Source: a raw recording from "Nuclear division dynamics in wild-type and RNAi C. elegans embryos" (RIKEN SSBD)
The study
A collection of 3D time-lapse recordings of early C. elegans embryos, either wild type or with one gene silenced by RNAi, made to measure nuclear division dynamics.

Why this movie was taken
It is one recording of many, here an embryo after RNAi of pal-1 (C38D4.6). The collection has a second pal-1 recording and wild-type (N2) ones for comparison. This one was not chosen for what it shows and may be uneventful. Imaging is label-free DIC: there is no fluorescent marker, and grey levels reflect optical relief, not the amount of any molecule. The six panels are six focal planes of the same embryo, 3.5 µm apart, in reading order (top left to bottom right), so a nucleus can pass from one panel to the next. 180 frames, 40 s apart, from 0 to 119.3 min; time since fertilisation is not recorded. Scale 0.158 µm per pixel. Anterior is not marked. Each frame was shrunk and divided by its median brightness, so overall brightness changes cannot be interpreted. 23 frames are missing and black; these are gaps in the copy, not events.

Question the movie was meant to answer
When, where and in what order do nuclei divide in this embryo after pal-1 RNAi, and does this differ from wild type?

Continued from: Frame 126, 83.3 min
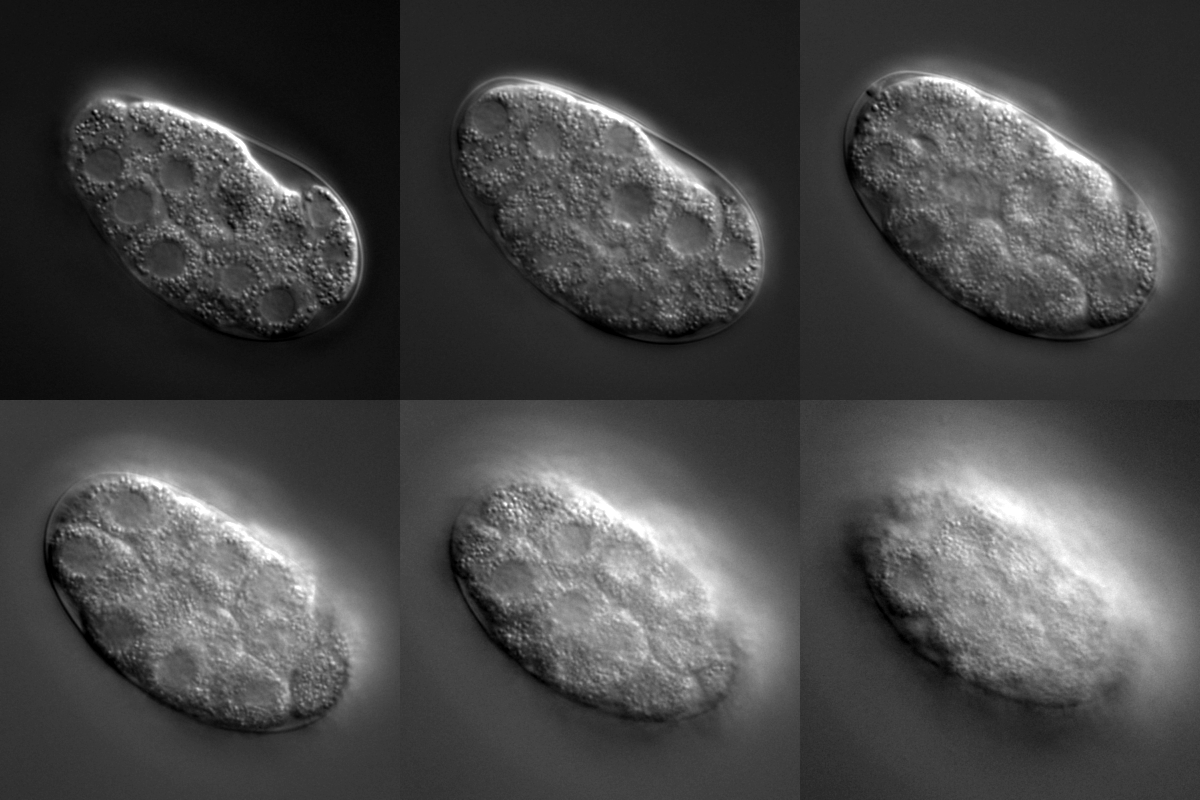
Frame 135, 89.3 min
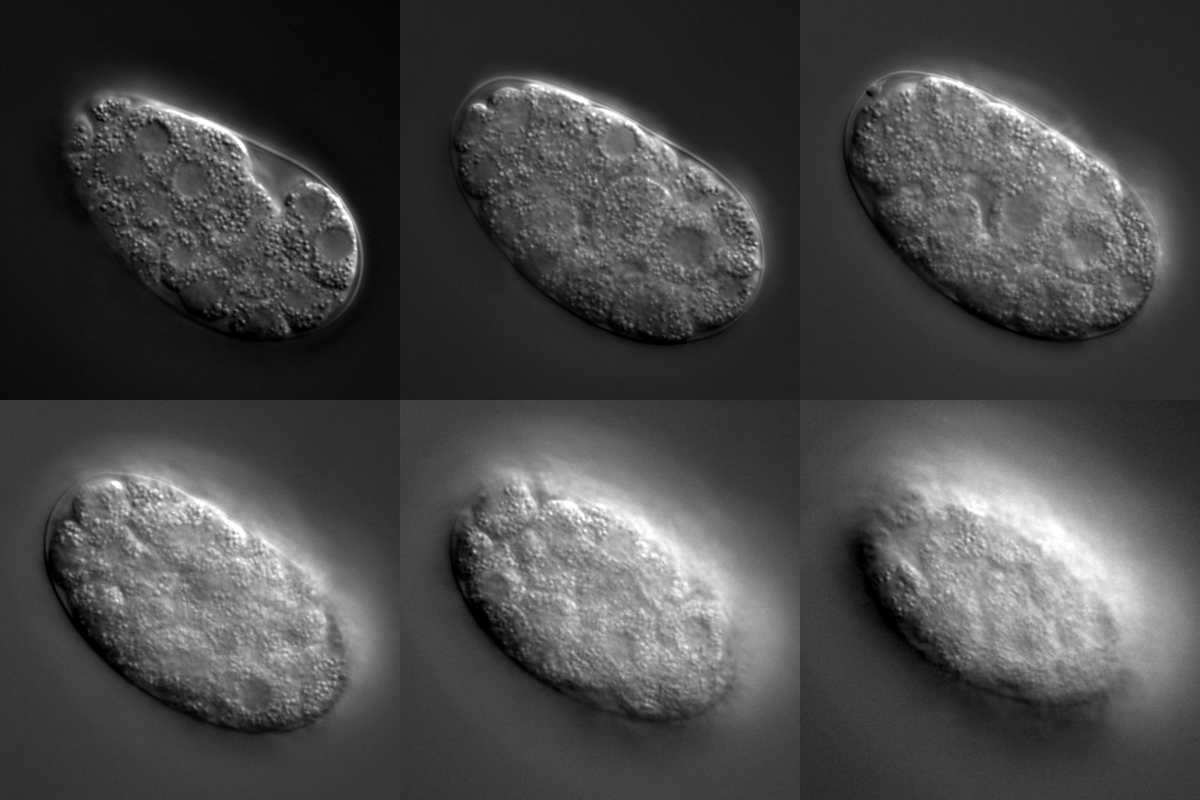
The two E daughters are moving further inward while the AB lineage goes through another round of mitosis around them. Both E nuclei remain intact, but their sharpest focus shifts from the second plane towards the third, a descent of roughly one 3.5 µm step, Ea ahead of Ep. The surface notch deepens beside two posterior cells with large clear nuclei, probably P4 and D. In the second plane the gap under the eggshell largely fills, so neighbours are probably spreading over the ingressing cells. A small cleft opening beside the anterior E nucleus by 88.0 min is probably blastocoel, widened as nearby cells round up.

AB nuclei in shallow and deep planes alike kept their outlines to about 85–86 min, and most lost them between about 86 and 89 min, without a clear order by depth. This follows the previous AB entry by about 24–26 min, longer than the last cycle, as in wild type. Lobed anterior cells at 89.3 min suggest cytokinesis. Two shallow ventral nuclei, probably MS-derived, stay in interphase.

In the deep posterior a small nucleus has re-formed among the cells that rounded at about 82 min, so the C daughters have probably completed cytokinesis. E's prolonged interphase and ingression look normal; C-lineage fate is still untested.

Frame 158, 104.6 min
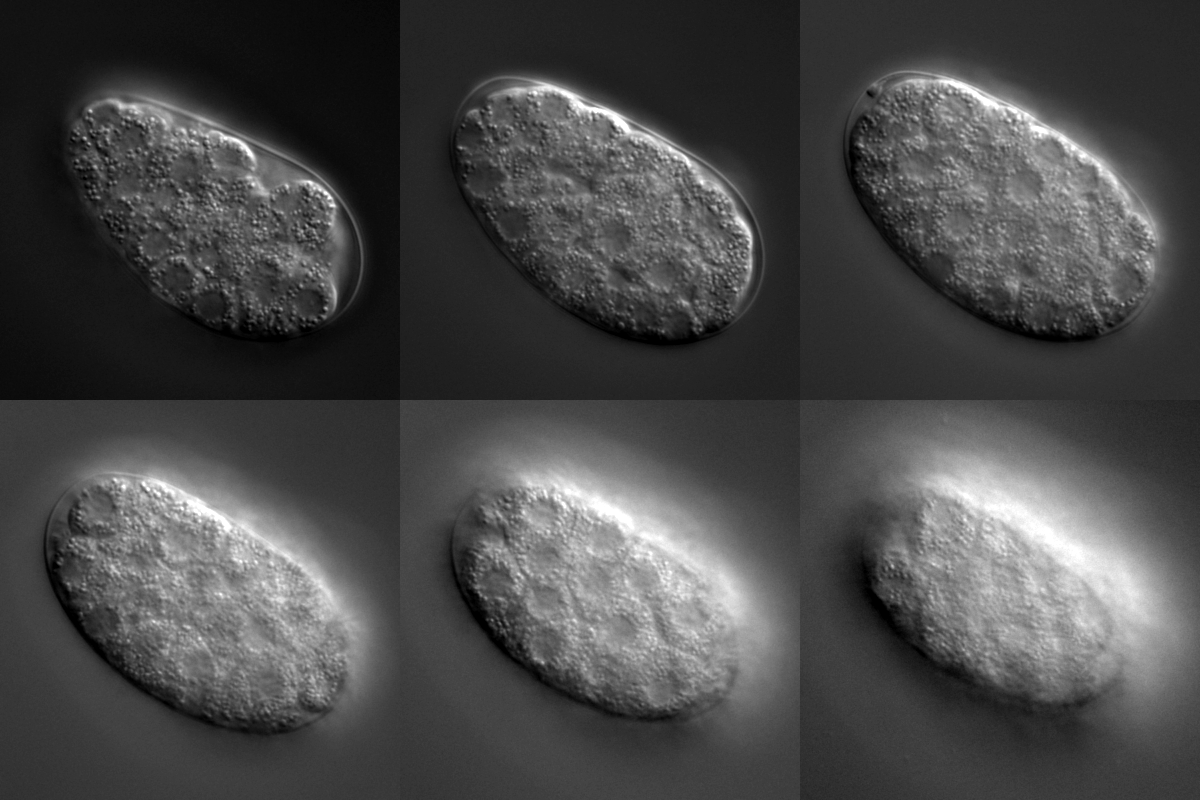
The embryo has finished its latest AB mitosis, and the two E daughters have entered mitosis after moving inward, one before the other. Small AB nuclei re-form from about 92 min and are distinct in several planes at 97–99 min. Ea's nucleus loses its outline by 91.3 min, about 38 min after E's own breakdown; Ep's is still a clear disc at 92.7–93.3 min and fades only at about 94–96 min, at roughly 41–42 min. These long intervals fit the gap phase known in E daughters, but I cannot trace four E nuclei through the crowded interior.

The internal cleft, probably blastocoel, persists in the third plane to about 100 min, then narrows there, though a slit remains one plane shallower at 104.6 min. The surface notch becomes shallower while a cell in front of it bulges toward the posterior pair, suggesting neighbours are covering the ingression site.

Shallow MS-derived nuclei fade at about 99–101 min, some 24 min after the MS daughters divided, so they probably entered mitosis then. The posterior cells, probably D and P4, draw away from the eggshell. D's large nucleus drops from the shallowest plane to the next but stays intact to 103.3 min and begins to fade at 104.0–104.6, so D is probably only now entering mitosis, about 39 min after P3 divided. The nucleus I take as P4's is still visible; wild-type D and P4 show the largest sister asynchrony (PMC4501849). D normally depends on PAL-1 for its fate, but its timing cannot be called normal without matched wild-type cells.

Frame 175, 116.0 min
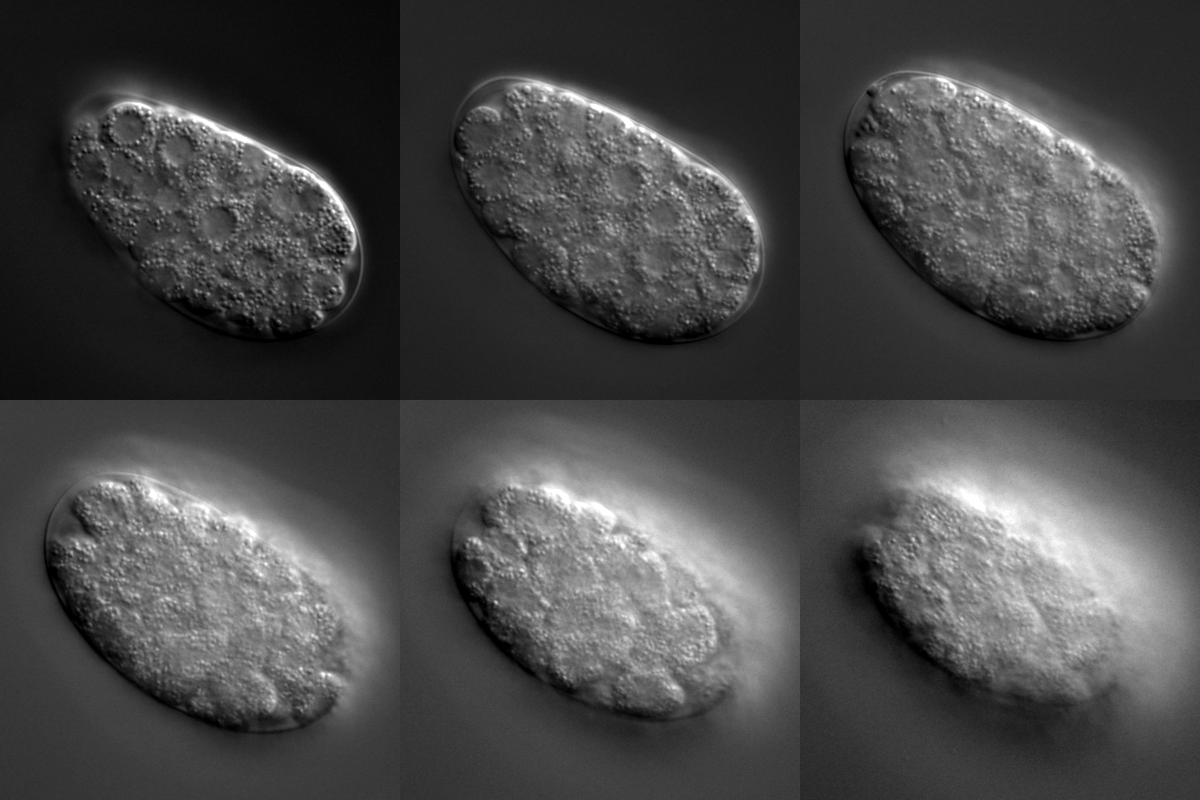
The embryo has largely closed the surface over its ingressed cells, and AB descendants at many depths have begun another mitosis. The notch persists through 112 min, shallows by 114 and is gone by 116, when the shallowest plane shows cells with clear nuclei lying almost flush against the eggshell. Neighbours, probably including MS descendants back in interphase, have likely spread across the gap through adhesion and cortical contraction. Inward movement of P4 could contribute, but I cannot follow it.

A small rounded cell emerges at the posterior edge at about 106.6 min, then persists, broadens and shows a distinct nucleus by about 113–114 min. It is therefore not a transient bleb. It appears next to D's position about 2–3 min after D's nucleus faded, so it is probably one of D's daughters, which would mean that D has divided.

Many nuclei are clear until 110.6–112 min, then fade as cells round and clefts open by 116 min; most in the deepest plane and some in shallower ones have gone by then, while other shallow nuclei persist. This comes about 25–28 min after the previous AB entry, slightly longer than the last cycle and continuing the normal slowing. Gastrulation appears grossly normal; C and D fates remain untested.

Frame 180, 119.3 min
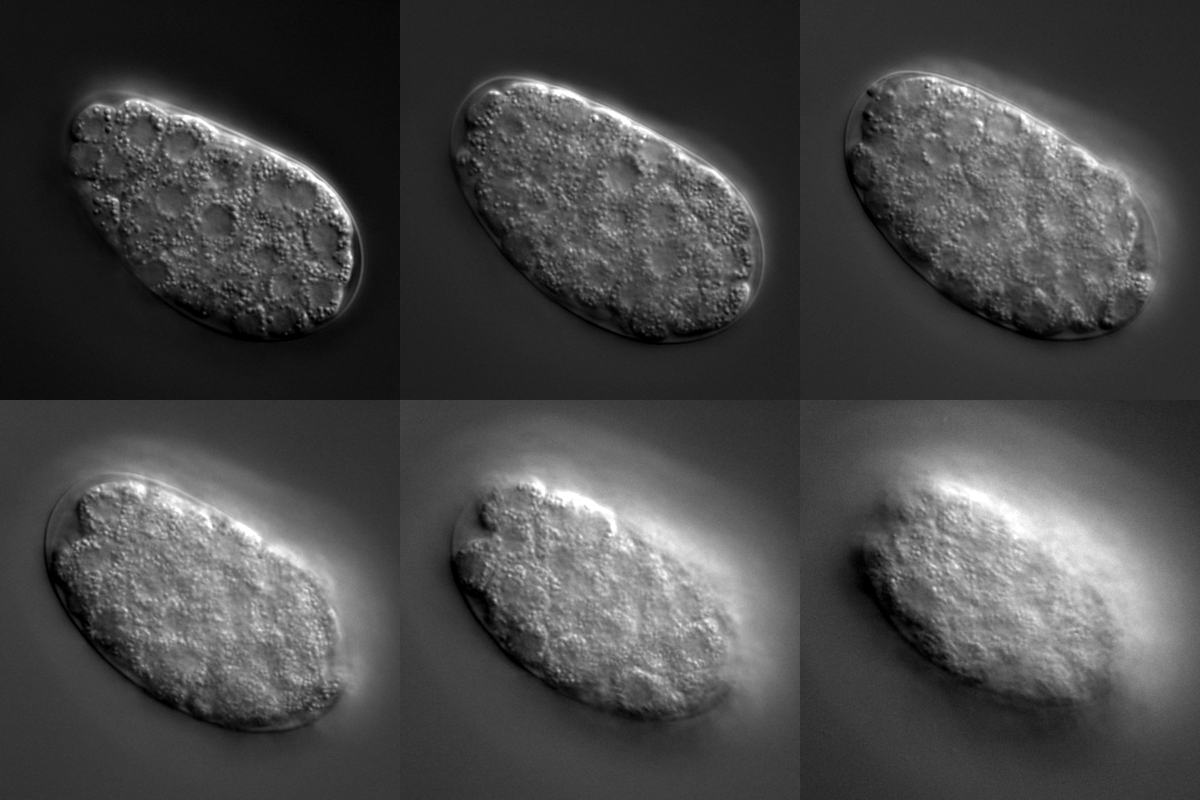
The AB descendants are passing through their latest mitosis. Between about 117 and 119.3 min, several pale, rounded nuclear regions emerge in the third plane where outlines were vague at 116 min, so some cells have probably rebuilt their nuclei. Posterior cells bulging in the fifth plane have flattened, consistent with falling mitotic tension, while anterior clefts persist; individual cytokineses cannot be traced in the crowded interior. Most shallow nuclei stay intact, so lineages remain on different clocks.

The ventral surface stays closed. From about 118 min a posterior gap opens under the eggshell in the third plane as a cell draws inward beside a small rounded neighbour with a distinct nucleus, probably the presumed D daughter. Rounding or posterior internalisation, perhaps of another D daughter or P4, could explain this.

The recording ends with division order and gastrulation grossly like wild type. C, its daughters and probably D have all divided, but their fates, where PAL-1 loss should matter most, cannot be read from DIC. Later C and D divisions and knockdown strength also remain unresolved; subtle delays would need comparison with the N2 recordings.

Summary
Maternal polarity gives this embryo unequal cells, and their descendants then divide on separate clocks. Pronuclei met at 0 min, lost their envelopes by 2.0 min, and the zygote was finishing its first mitosis by 6.0 min, making larger AB and smaller P1. AB's envelope broke down at about 15–17 min and P1's at about 18–19 min. ABa and ABp entered mitosis together near 29–30 min, followed by EMS (32.7–34.7) and P2 (36–38), giving eight cells by 42 min. AB descendants then cycled in near-synchronous rounds (entry at 43–45 and 60–63 min) that later slowed (about 86–89 and 111–116 min). Between them came MS, E, then C (52–57 min), P3 (about 65 min), the MS daughters (73–75 min), C daughters (79–80 min), Ea and Ep (90–91 and 94–96 min) and probably D (about 104 min). From about 80 min the E daughters moved inward before dividing; actomyosin constriction is the likely cause, but its force was not seen. Neighbours covered the site by 116 min. Lineage names after the eight-cell stage are inferred from position, continuity and timing.

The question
Largely answered for order, only partly for the comparison. Early order and timing are readable: AB before P1, AB daughters, EMS, P2 (28.7–42 min), then four AB cells, MS, E and C (43.3–58.7 min). C entered mitosis about 2–4 min after E, its daughters about 22–24 min later, and the probable D about 39 min after P3 divided. The sequence matches published wild type, with no gross delay. That is expected, since PAL-1 mainly specifies later C and D fates. Without cell-by-cell N2 timings, or evidence of knockdown, this movie cannot exclude subtle differences or show that pal-1 is dispensable for timing.

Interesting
1. The eight-cell embryo rearranged in one rotational sense while P2 divided (38–42 min). The deep ABp daughter's nucleus moved about 11 µm ventrally and MS about 5 µm away from the ventral edge, but E and the shallow ABp daughter moved less than 2 µm. This fits chiral morphogenesis, in which ABpl moves ventrally and the midline tilts (PMC6776615), better than a rigid roll; compression by the mount could still contribute. The movement is fairly certain, its cause is not. Test: image cortical myosin in free and compressed embryos, with and without RhoA-pathway knockdown.

2. Ea lost its nucleus at 90–91 min, but Ep kept a clear one about 3–4 min longer. This could reflect normal sister asynchrony, different depths of ingression or a slower Ep clock. Moderately sure, because both nuclei sank between planes. Test: trace histone-labelled Ea and Ep in several pal-1 and N2 embryos.

3. The probable D nucleus persisted to about 103 min and faded at 104–105, and a small posterior cell appeared beside it from 106.6 min; a gap opened nearby at 118–119.3 min. The small cell is probably a D daughter, with internalising D descendants or P4, or abnormal posterior packing after PAL-1 loss, opening the gap. Identity is likely, not proven. Test: P-granule and membrane markers, lineage tracing, and the second pal-1 and N2 recordings, with terminal phenotype confirming knockdown.

